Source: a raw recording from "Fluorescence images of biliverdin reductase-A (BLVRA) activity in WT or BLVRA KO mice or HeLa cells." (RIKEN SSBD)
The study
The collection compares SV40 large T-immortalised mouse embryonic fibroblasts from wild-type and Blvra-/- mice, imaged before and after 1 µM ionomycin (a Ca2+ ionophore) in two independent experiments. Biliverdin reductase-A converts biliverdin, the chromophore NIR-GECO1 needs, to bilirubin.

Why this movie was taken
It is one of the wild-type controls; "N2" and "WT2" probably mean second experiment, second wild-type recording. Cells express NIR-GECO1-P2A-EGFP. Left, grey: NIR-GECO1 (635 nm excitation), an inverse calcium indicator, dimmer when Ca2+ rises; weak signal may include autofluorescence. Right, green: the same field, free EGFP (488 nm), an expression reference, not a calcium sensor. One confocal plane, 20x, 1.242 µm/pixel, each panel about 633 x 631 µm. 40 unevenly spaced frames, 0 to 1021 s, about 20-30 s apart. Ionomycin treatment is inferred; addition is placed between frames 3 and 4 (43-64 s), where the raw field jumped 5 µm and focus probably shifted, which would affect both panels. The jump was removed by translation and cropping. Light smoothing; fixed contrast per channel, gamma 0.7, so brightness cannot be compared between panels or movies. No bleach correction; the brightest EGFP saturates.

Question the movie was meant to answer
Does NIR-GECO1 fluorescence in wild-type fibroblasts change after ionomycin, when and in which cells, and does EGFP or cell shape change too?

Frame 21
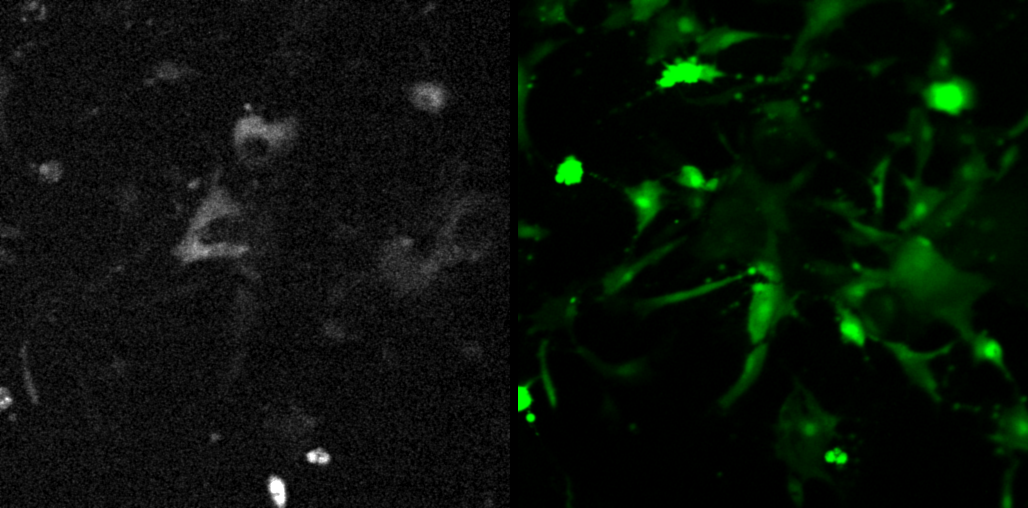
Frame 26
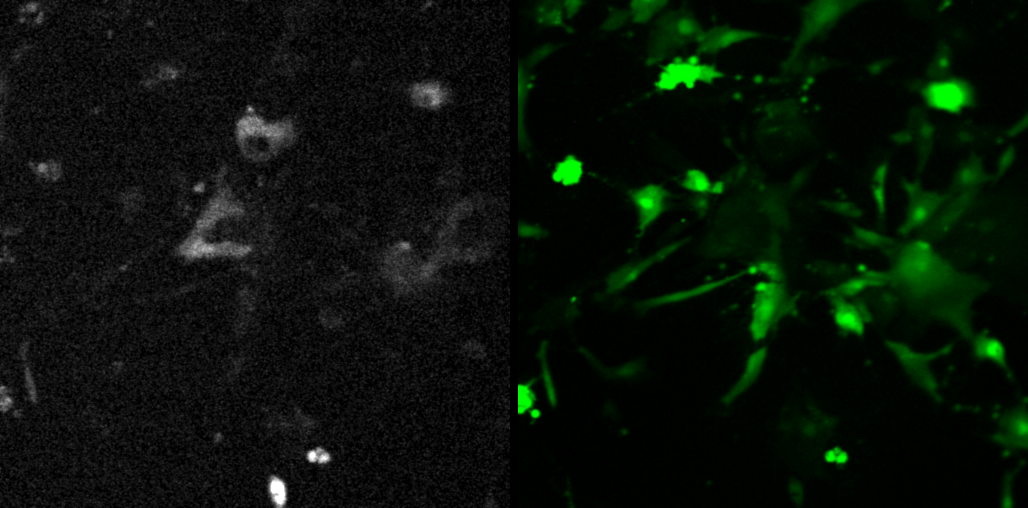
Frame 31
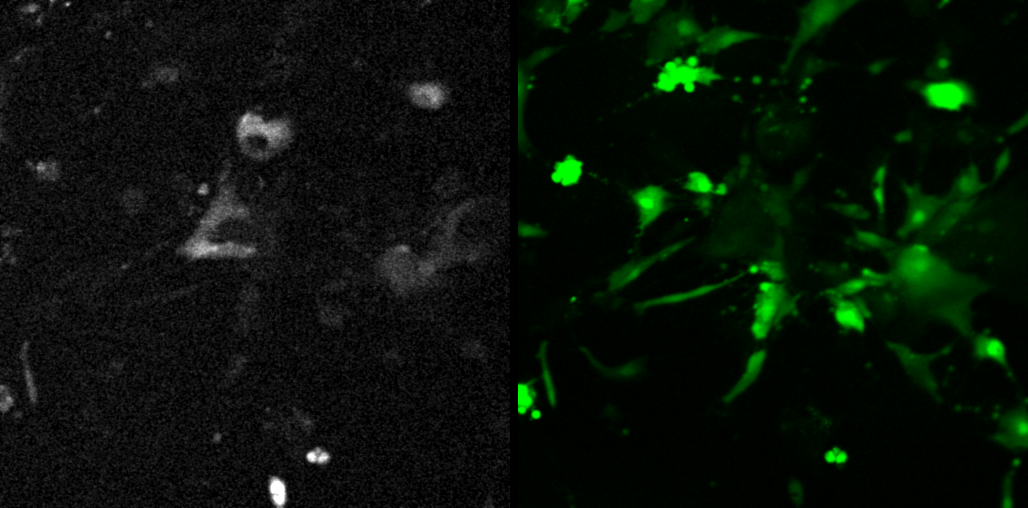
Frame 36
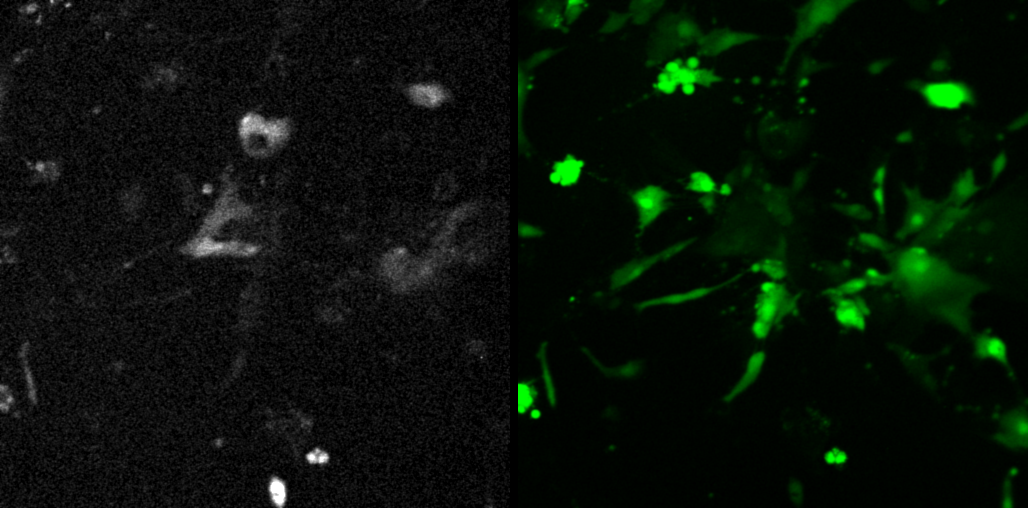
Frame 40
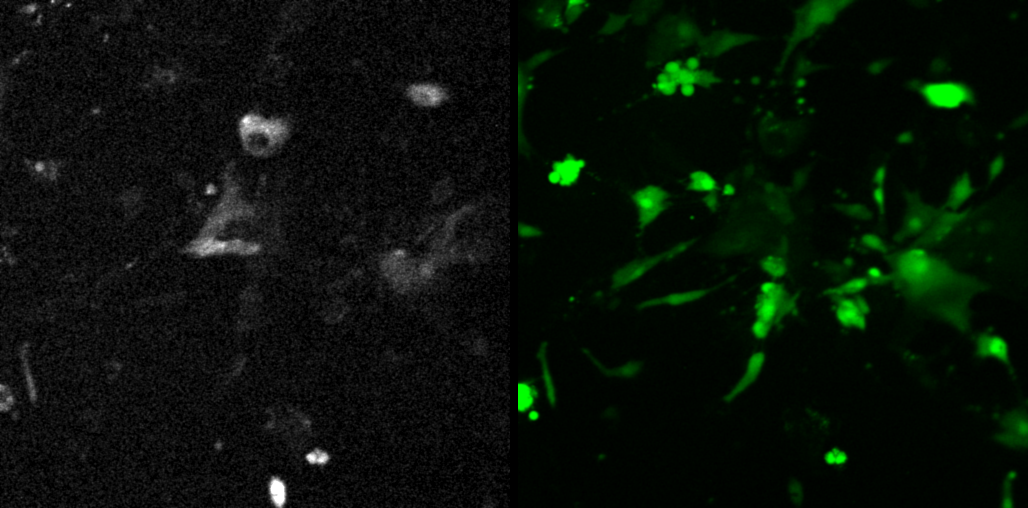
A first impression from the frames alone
Attached, unrounded cells lose cytosolic EGFP while a fully rounded, blebbed cell keeps it. Seen: the broad cell fades from about 550-576 s and the triangular cell from about 733 s, with little change of outline. The left-margin ball, which collapsed at 288-314 s and blebbed from 445 s, keeps nearly all its EGFP to 1021 s. Known: free EGFP can leave through a permeabilised membrane. Inference: dramatic shape collapse is not the step that decides membrane failure. Collapse may even relieve membrane tension and supply spare membrane, while cells that remain pinned and stretched may rupture more easily under Ca2+ overload. Saturation could hide a partial leak in the ball, and one plane can miss a lifting cell.

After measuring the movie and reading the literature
Dying fibroblasts lose GFP, whatever their shape
After a presumed calcium ionophore, two mouse fibroblasts that stayed attached lost their green protein within minutes, one of them with a faint cloud appearing in the medium around it, while one collapsed, blebbed neighbour kept its own; across both affected movies, collapse neither predicted nor clearly prevented the loss.

The question is whether fibroblasts that stay attached after ionophore lose free EGFP while a collapsed, blebbing cell keeps it, and whether collapse therefore protects the membrane. No dye, z-stack or untreated movie exists, so membrane failure and its cause are inferred.

The contrast between the three named cells is real. The broad cell loses 95% of its nuclear EGFP from about 532-558 s with a decay constant near 50 s; the triangular cell starts at about 614-722 s and falls some four times more slowly. The ball keeps all its measurable EGFP to 1021 s. Saturation covers about a third of it, but its unsaturated rim brightens.

For the broad cell, leakage is the best reading. Nucleus and cytoplasm empty together and residual puncta stay put. As it fades the medium brightens more beside it than further away; the gradient is absent before and after, is steepest at this cell among the positions tried, and survives four choices of rings. The signal is faint, about two grey levels. It is also one cell: an automatic test over 13 fading segments here and 18 in WT3 found no greater local rise than around retained segments, and scored this cell inside the control range. Leakage elsewhere is inferred from emptying in place.

The interpretation fares less well. The broad cell had itself lost about 30% of its area before fading. Another collapsed, blebbed cell lost at least 35% of its EGFP after about 800 s, though lifting is not excluded. The large right-hand fibroblast stays spread and retains EGFP. Over both affected movies, 13 of 39 segments whose EGFP had become strongly concentrated lost more than half, against 22 of 58 others. Concentration is only a proxy and segments include fragments. In these two movies collapse and EGFP loss are separable; protection by collapse is unsupported.

Loss occurs here and in WT3 (22 of 36 segments), in none of WT1's 44 or the 240 segments of three knockout movies. The affected fields are sparser and contract more, so genotype, density and effective dose cannot be separated.

The source paper uses EGFP as a reference one minute after ionomycin, before this loss, and the passages read report no late leakage. The nearest opened paper, on NINJ1 in ferroptosis, already separates rounding or ballooning from membrane failure; related work shows ballooned but unruptured cells and strain-induced rupture. What remains is a new instance of known biology, with one cell's EGFP apparently seen spreading into the medium. An impermeant dye, z-stacks and unsaturated EGFP would settle whether collapse delays failure.

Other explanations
1. Lifting out of the focal plane: about 5% broad, 12% triangular. Against: fixed puncta, unchanged neighbours, medium rise around the broad cell. For: single plane; the triangular cell has no medium signal. For cell 17 it is a live rival (about 25%): no medium signal either.
2. Bleaching (under 3%): neighbours under the same laser stay at 0.9-1.3 and onset is staggered.
3. Quenching or acidification inside intact cells: about 5% broad, 8-10% triangular. Against in the broad cell: signal outside it.
4. Collapse protects the membrane by lowering tension (about 8% as a rule). For: the ball retains EGFP, without a local background gradient (45.6 near, 42.9 far); and 2 of 2 named attached cells fade before cell 17. Against: cell 17; concentrated segments lost 9 of 35 against 4 of 26 in main and 4 of 4 against 18 of 32 in WT3; circularity rho -0.09, p=0.5 (main), +0.11, p=0.5 (WT3); concentration ratio rho -0.29, p=0.02 (main), +0.19, p=0.27 (WT3). One mixed item: segments rounder than 0.7 lost 6 of 17 against 7 of 44 in main, 3 of 6 against 19 of 30 in WT3.
5. The ball leaks but saturation hides it (about 15%): the rim brightens, but a small slow leak is not excluded.
6. The ball fails after the movie ends (about 50%; compatible with the main explanation): cell 17 began to fade only after about 800 s.

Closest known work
Nearest: PMC10987646 (opened in passages): NINJ1 in ferroptotic macrophages and fibroblasts. Same: Ca2+ influx, ballooning or rounding, and loss of membrane integrity with cytosolic protein release are separable steps. Differs: ferroptosis inducers, dye and LDH readouts; no attached-versus-collapsed comparison. What is left as new is small: an ionophore-context example in MEFs, with one cell's EGFP appearing in the medium.
PMC11527205 (opened in passages, preprint): imposed stretch ruptures membranes of adherent cells, NINJ1 lowers the threshold; no ionophore.
PMC9754625 (opened in passages): glycine or NINJ1 loss leaves dying macrophages ballooned but unruptured, so shape change without lysis is known; pyroptosis.
PMC10380776 (opened in passages): Ca2+ linked to NINJ1-dependent rupture in acinar cells; no EGFP leakage imaging in the passages seen.
PMC10511041 (opened in passages): source; same cells and drug; no EGFP leak reported.
PMC3918691 (search abstract only): ionomycin disrupts actin and sheds microparticles in lymphoma cells.

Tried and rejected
General plume test over all fading segments: negative in both movies. Plume at the triangular cell, cell 17, cell 1 or the ball: none resolved; cell 29 gives a weak near excess (9.1 against 4.9e-4), inside the kept-segment range. Shape or concentration as predictor of retention: no consistent relation. Repeated frames: none (consecutive differences 1.55-8.6). Genotype effect: not claimed, since WT1 also lacks loss and the KO fields are more covered (0.74-0.80 against 0.40 main and 0.24 WT3).
PROCESSING: one confocal plane, so out-of-plane movement can mimic loss. Saturation hides changes in the ball and cell 17. The cloud is faint, about 2 grey levels of 255 near the display floor, averaged over 1,448-7,655 pixels; gamma, clipping and video compression could distort its size. They would not readily centre it on a dimming cell at the right time, but raw data are needed. Glare from the cell would fall, not rise. WT3's last frames dim even in stable cells (1.02 to 0.93), so part of its final drop may be focus. Literature searches found no attached-versus-collapsed comparison under ionophore.

